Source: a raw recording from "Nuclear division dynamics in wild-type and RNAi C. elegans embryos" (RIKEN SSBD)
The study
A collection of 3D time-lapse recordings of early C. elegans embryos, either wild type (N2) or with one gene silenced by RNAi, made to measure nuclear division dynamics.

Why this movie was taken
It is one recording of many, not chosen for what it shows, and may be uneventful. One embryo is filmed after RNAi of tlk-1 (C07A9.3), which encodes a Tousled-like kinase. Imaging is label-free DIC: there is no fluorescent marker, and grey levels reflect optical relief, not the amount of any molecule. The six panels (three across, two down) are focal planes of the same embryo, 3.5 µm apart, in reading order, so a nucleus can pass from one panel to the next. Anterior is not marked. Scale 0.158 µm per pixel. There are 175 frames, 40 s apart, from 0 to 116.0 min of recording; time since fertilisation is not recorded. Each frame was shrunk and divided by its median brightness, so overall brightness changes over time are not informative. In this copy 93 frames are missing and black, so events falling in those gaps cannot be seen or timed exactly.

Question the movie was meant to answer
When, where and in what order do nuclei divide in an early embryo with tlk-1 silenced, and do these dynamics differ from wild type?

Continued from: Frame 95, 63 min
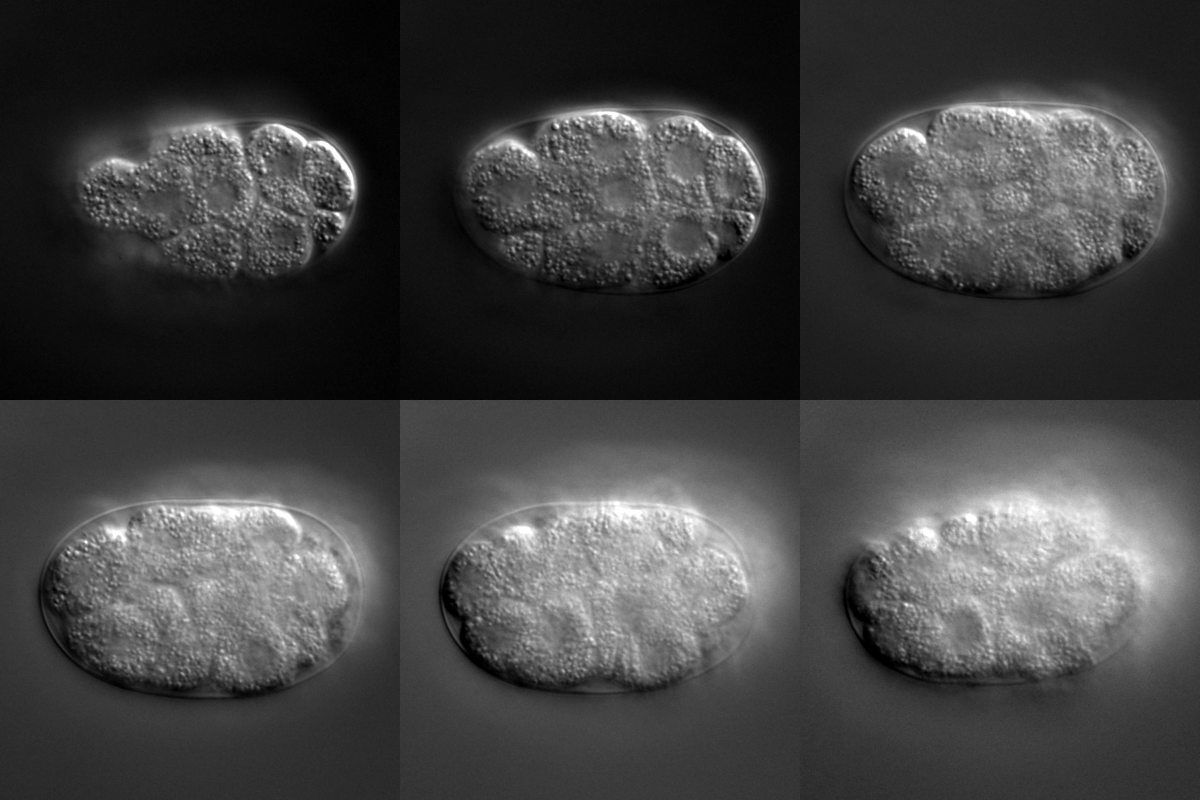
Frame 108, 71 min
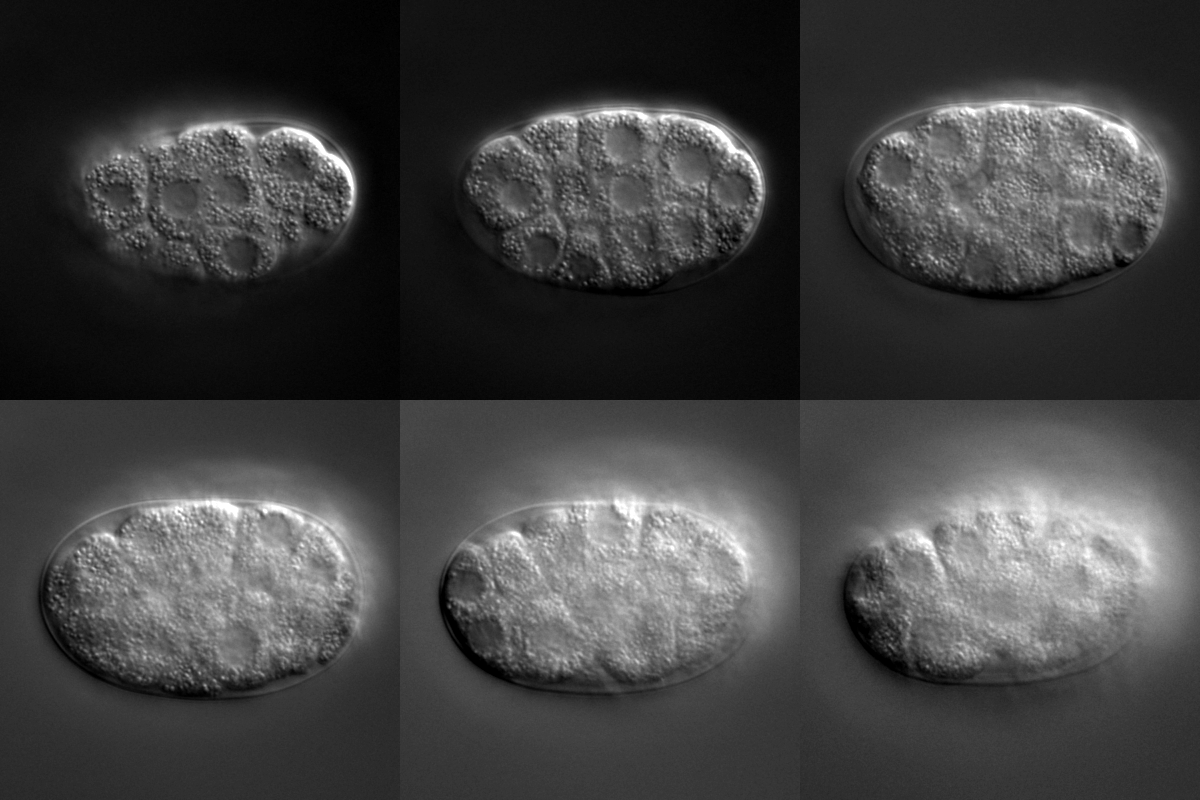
The AB cells have finished the mitosis under way at 63 min, and their daughters are back in interphase. Vague clear zones have been replaced by sharply bounded single nuclei in smaller cells, separated by new boundaries anteriorly, dorsally and ventrally. If all eight divided, the embryo now has 16 AB cells and about 24 in total, but I cannot count every cell in the deeper planes. The volume per cell halves because cleavage adds no growth.

Ca keeps a large nucleus on the shallow flank and Cp one dorsally behind it. P4 now shows its own bounded nucleus in the third plane, in the small posterior-ventral cell.

Ep's nucleus leaves the second plane for the third by 67 min, and a similar nucleus, probably Ea's, lies one plane deeper, with fluid space widening ventrally. In wild type, Ea and Ep begin ingressing at the 26-cell stage [PMC3583717] by apical myosin contraction, so this may be early gastrulation, though displacement could explain it. With tlk-1 targeted, I see no failed cytokinesis or fragmented nuclei.

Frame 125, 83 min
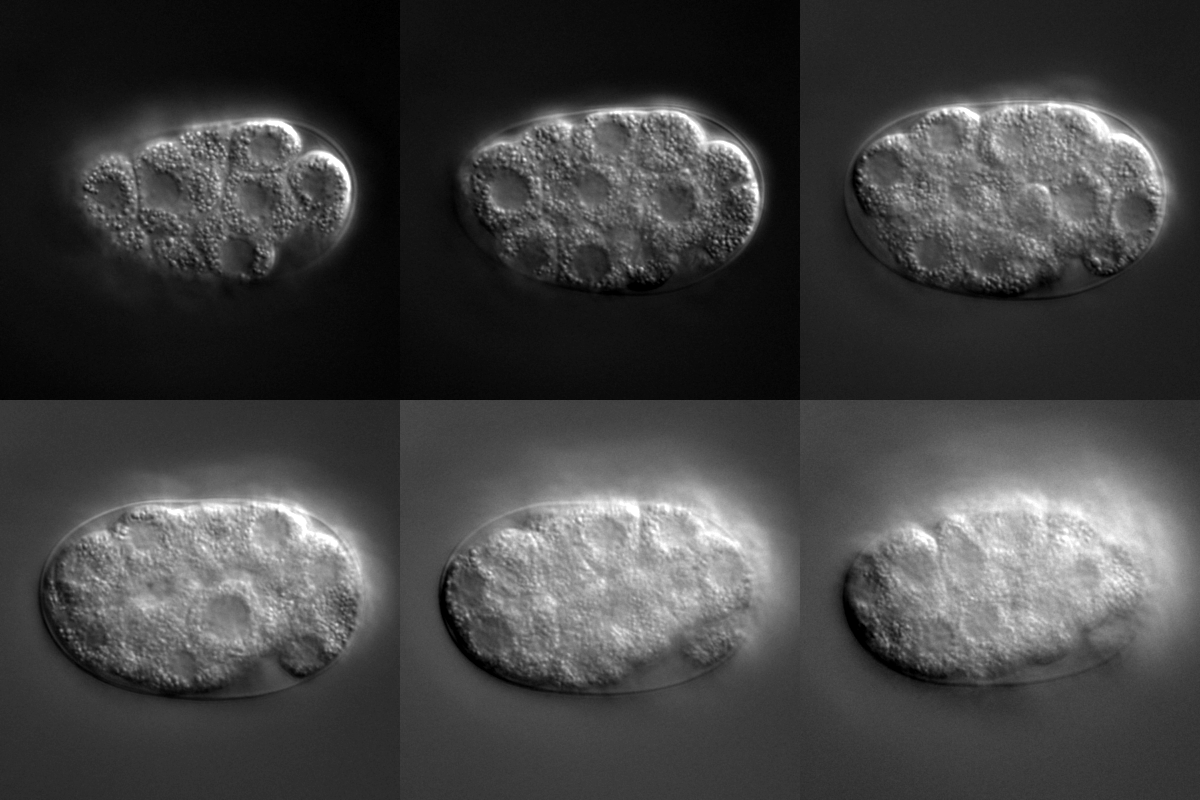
Gastrulation now looks likely, and the two C daughters divide beside it. Ea and Ep are probably moving inward: a fluid-filled ventral-posterior cleft appears by 77 min and deepens by 83 min. Beside it, two large, bounded nuclei in the third and fourth planes shift dorsally, toward the embryo's interior. In wild type, apical actomyosin contraction drives this ingression, and surrounding cells later extend over the gap [PMC3583717]; that closure is not yet visible. P4 rounds up at the cleft's posterior edge and extends into deeper planes. The E nuclei remain in interphase, fitting the gap phase added to the gut cycle.

Ca's nucleus, central on the shallow flank, and Cp's, dorsal and posterior, are clear at 77 min and indistinct at 79. An elongated clear zone then replaces Ca's at 80 min, and by 83 min several new single nuclei and clefts occupy the dorsal-posterior flank. Ca and Cp have therefore divided nearly together, about 22–25 min after they were born. The AB nuclei stay bounded meanwhile, so this is a C-lineage division and not a loosening of AB synchrony.

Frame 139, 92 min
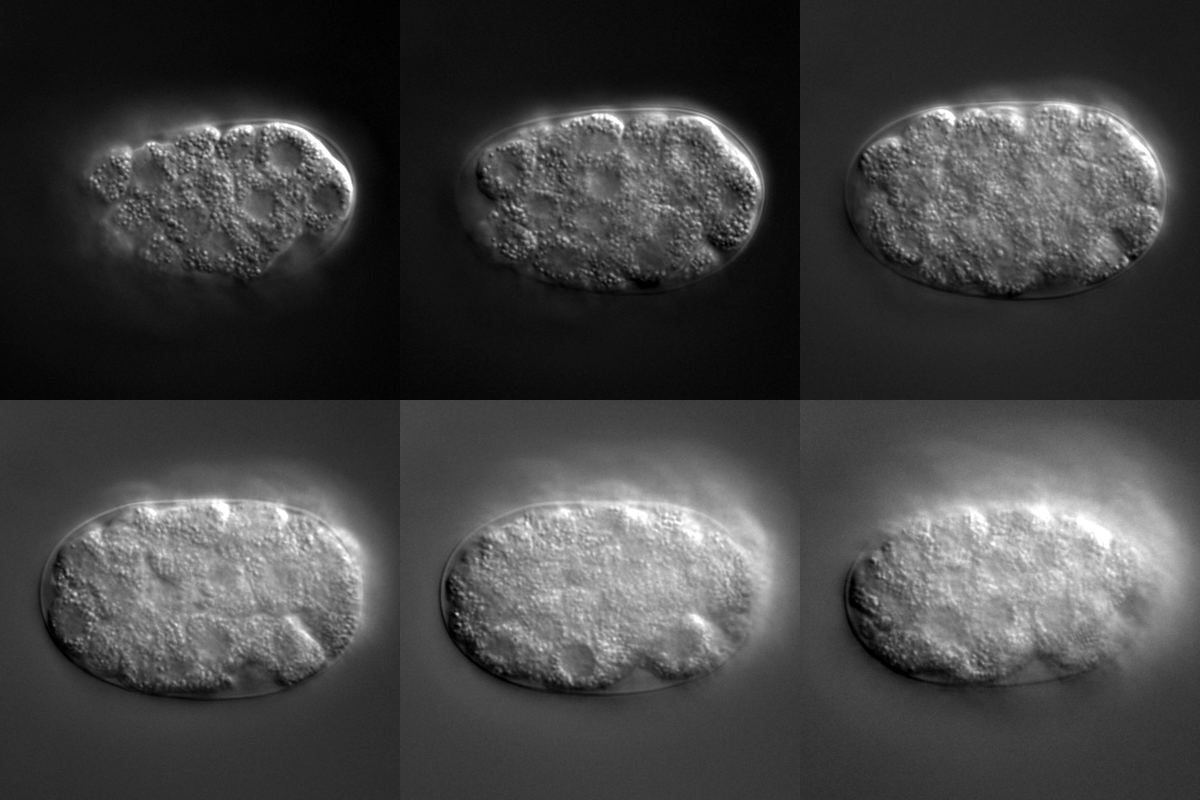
Most AB-derived cells have finished another division, while gastrulation continues. Several anterior and dorsal AB nuclei are still large and bounded at 85 and 88 min, some cells rounding up; by 92 min they have given way to smaller cells with new boundaries and a notch at the anterior pole. Mitosis itself fell between 88 and 92 min, roughly 25–30 minutes after the previous AB round, so the cycle has lengthened from about 16 min. AB cycles also lengthen in wild type, to about 21–25 min at this round in one recording from this collection. A modest delay with tlk-1 targeted is therefore possible, but one embryo and unrecorded temperature cannot establish it. The C granddaughters on the dorsal flank keep bounded nuclei throughout, so they do not join this round.

The ventral cleft has largely filled in the third plane but remains open deeper, beside a smooth, rounded cell, perhaps P4 or a displaced neighbour. Neighbours are therefore probably starting to cover the ingressing gut cells. A large interior nucleus, presumably Ep's, is still bounded at 88 min; by 92 min neither E nucleus is distinct. They may have entered mitosis, which in wild type follows internalisation, but displacement beneath granular cytoplasm could hide them equally well.

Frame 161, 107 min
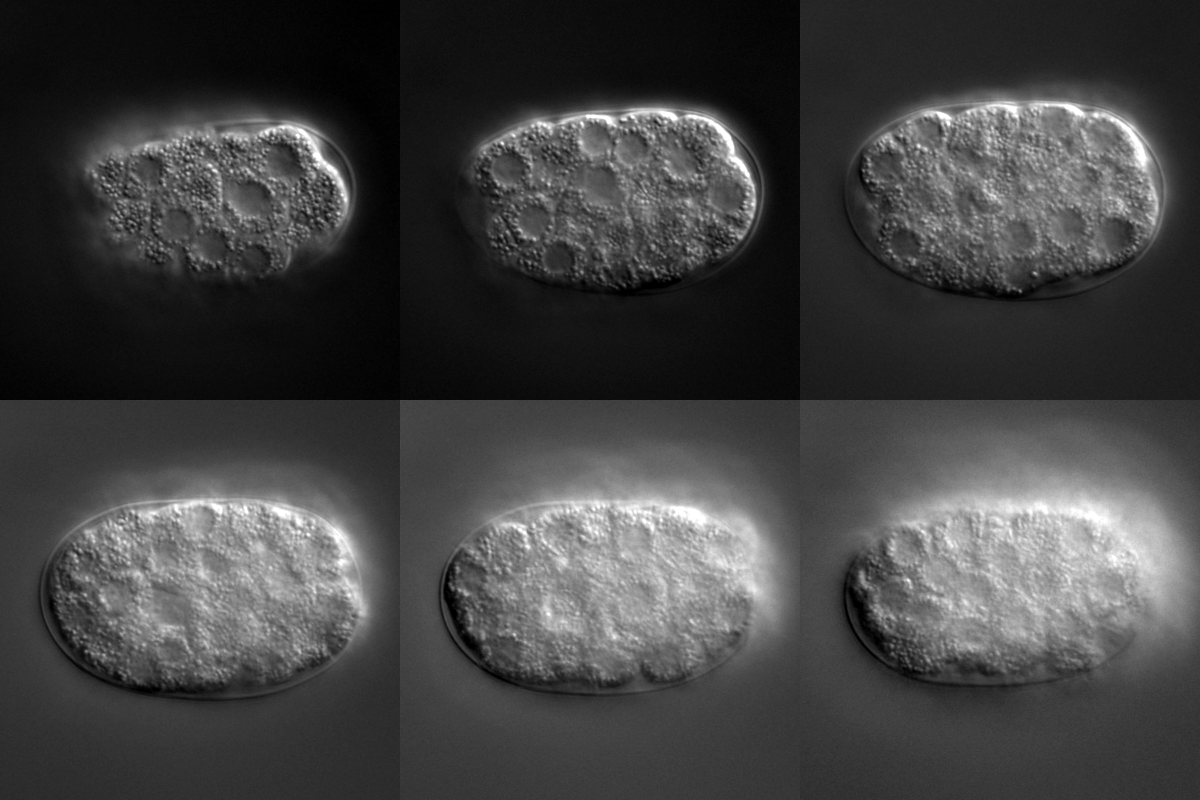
The AB-derived cells are in a longer interphase after their last division, and the ventral surface is sealing over the ingressed cells. Single, sharply bounded nuclei grow clearer on the shallow flank from 95 to 97 min, and the main ones there persist through 107 min, consistent with nuclear import and chromatin decondensation. No general division round is evident in this period.

One ventral-posterior cell does divide. At 95 min it holds a tall granule-poor zone crossed by a faint bar, probably its spindle with chromosomes. By 97 min the zone is banded across its middle, and by 98 min two rounded nuclei lie one above the other with granular cytoplasm between them, smaller at 100 min. This lone dorsoventral division shows that lineages now follow their own clocks; I cannot assign the cell with confidence.

The deep ventral cleft, still open beside the rounded cell at 97 min, has shrunk to a shallow notch in the fifth plane. Neighbours have probably spread across it, supporting gastrulation. Deep inside, an angular, sharp-edged clear space appears by 100 min. Its straight sides fit fluid trapped between cells better than a nucleus or spindle. Ea and Ep remain untraceable. With tlk-1 targeted, I see no general arrest or fragmented nuclei.

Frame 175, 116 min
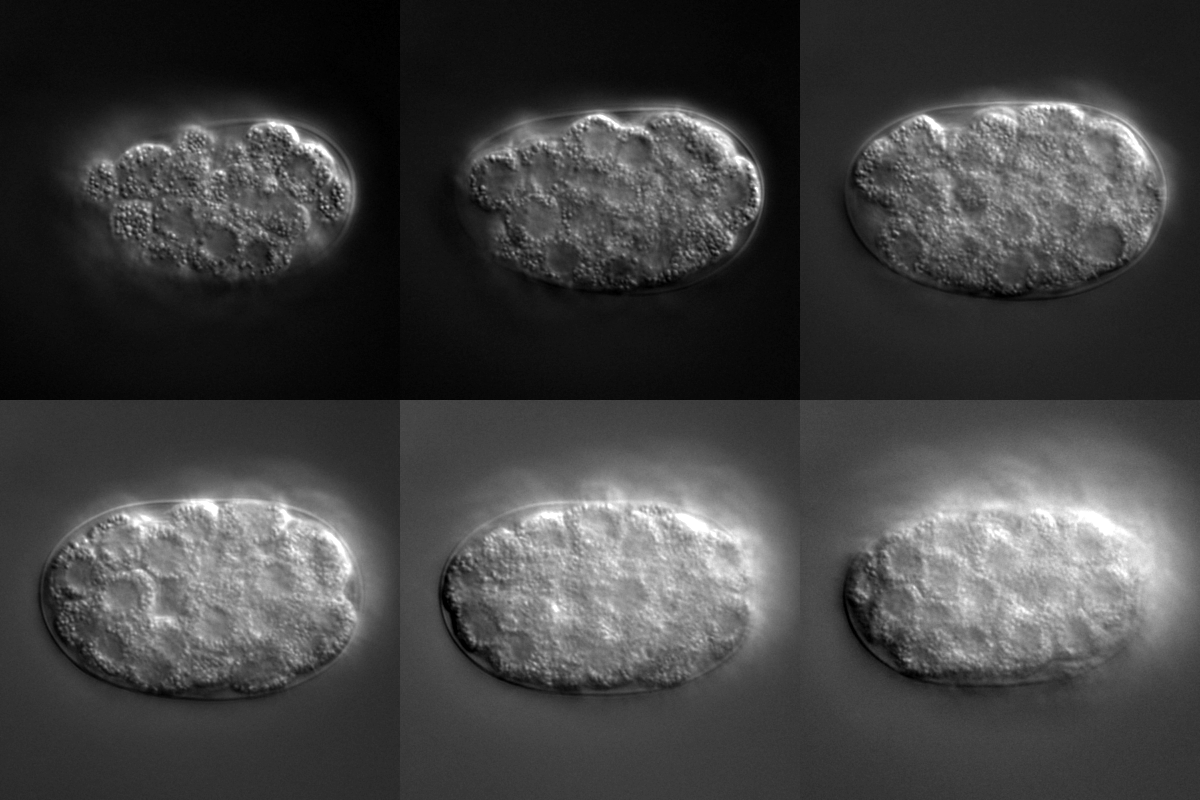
Another set of surface divisions begins, first in large cells that are probably of the C lineage. A large flank nucleus and a central one in the second plane, both sharp at 107–109 min, had stayed bounded since about 83 min, through the last AB round, so they probably belong to granddaughters of C. By 111 min both blur, fitting prophase or envelope breakdown, and the flank cell's nucleus becomes an elongated clear zone at 113–115 min, probably its spindle. That cycle is about 30 min, longer than the 22–25 min of Ca and Cp, so this lineage is slowing.

Anterior flank cells, probably AB-derived, also become smaller and knobbly with new clefts at 112–116 min, consistent with mitotic rounding and cytokinesis some 20–27 min after the AB round at 88–92 min. Dorsal nuclei beside a notch and several ventral-posterior ones stay bounded, so divisions are visibly staggered.

The ventral notch in the fifth plane is gone, supporting surface closure after gastrulation. Inside the anterior half of the fourth plane, the angular clear space persists between rounded nuclei with sharp, straight borders, consistent with a small fluid cavity.

Over the whole recording, tlk-1 RNAi caused no visible arrest, and the early division order resembles wild type; modest delays, missegregation or weak depletion remain possible.

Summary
The C. elegans zygote cleaves without growing, so repeated mitoses partition a fixed volume, while polarity and contact signals set each lineage's timing and orientation. Abutting pronuclei (0 min) gave way to a furrowing zygote at 5 min and a large AB and small P1 by 8 min. AB set up a transverse spindle at 17 min that skewed as it divided at 18–19 min; P1 divided by 23 min, giving four interphase cells. ABa and ABp divided together between 29 and 32 min, EMS by 38 min and P2 by 41 min. The four AB granddaughters were in mitosis at 46 min and divided by 48 min; MS probably divided from 52 min, E by 54 min, C at 56–58 min and P3 by 62 min, when the eight AB cells were again in mitosis. Ca and Cp divided together at 79–83 min, the sixteen AB cells at 88–92 min, and C granddaughters began from 111 min, so lineages drifted apart. A ventral cleft opened by 77 min as the presumptive gut cells moved inward, and had sealed in the visible planes by 116 min, consistent with gastrulation.

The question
Largely, for order; only partly, for timing. The order is clear through eight cells: zygote, AB, P1, ABa with ABp, EMS, then P2, and continues as AB granddaughters, MS (probable) and E, C, P3, then the next AB round. Positions are known by cell, with unequal P0, P1, P2 and P3 divisions. After about 65 min only C daughters and, less surely, E daughters can be followed individually. Times are intervals, because many mitoses fall in missing frames. In a wild-type recording from the same collection, the same order occurs, and the rounds up to the eight-cell AB division fall within about 2 min of those here. The next AB interval was 25–31 min here against 21–25 min there. One control and unrecorded temperature do not make this a tlk-1 effect. Normal-looking nuclei do not exclude chromosome missegregation, and weak tlk-1 depletion could explain the mild appearance.

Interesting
1. The ABa and ABp daughters became skewed at 32–34 min, with the shallow sister of each pair anterior. This probably reflects chiral cortical flow setting left–right asymmetry. A wild-type embryo lying the same way round skewed identically, so I am fairly confident that handedness is normal. Imaging labelled cortical myosin, with and without flow inhibition, would test the cause.

2. The sixteen AB cells divided later than in the wild-type recording, although earlier rounds matched. Chromatin assembly or the onset of zygotic transcription could become limiting at this stage when TLK-1 is low. Confidence is low: the interval is coarsely sampled and one control was compared. Histone-labelled embryos, several per condition at one temperature, would test it.

3. The presumptive E nuclei stayed bounded while moving inward (71–83 min). Their lengthened interphase may keep the cortex available for ingression. Identity rests on two cells born from E at 54 min, and the link is a guess. An end-1 or end-3 reporter with labelled myosin and histone, plus forced early E division, would test whether ingression then fails.

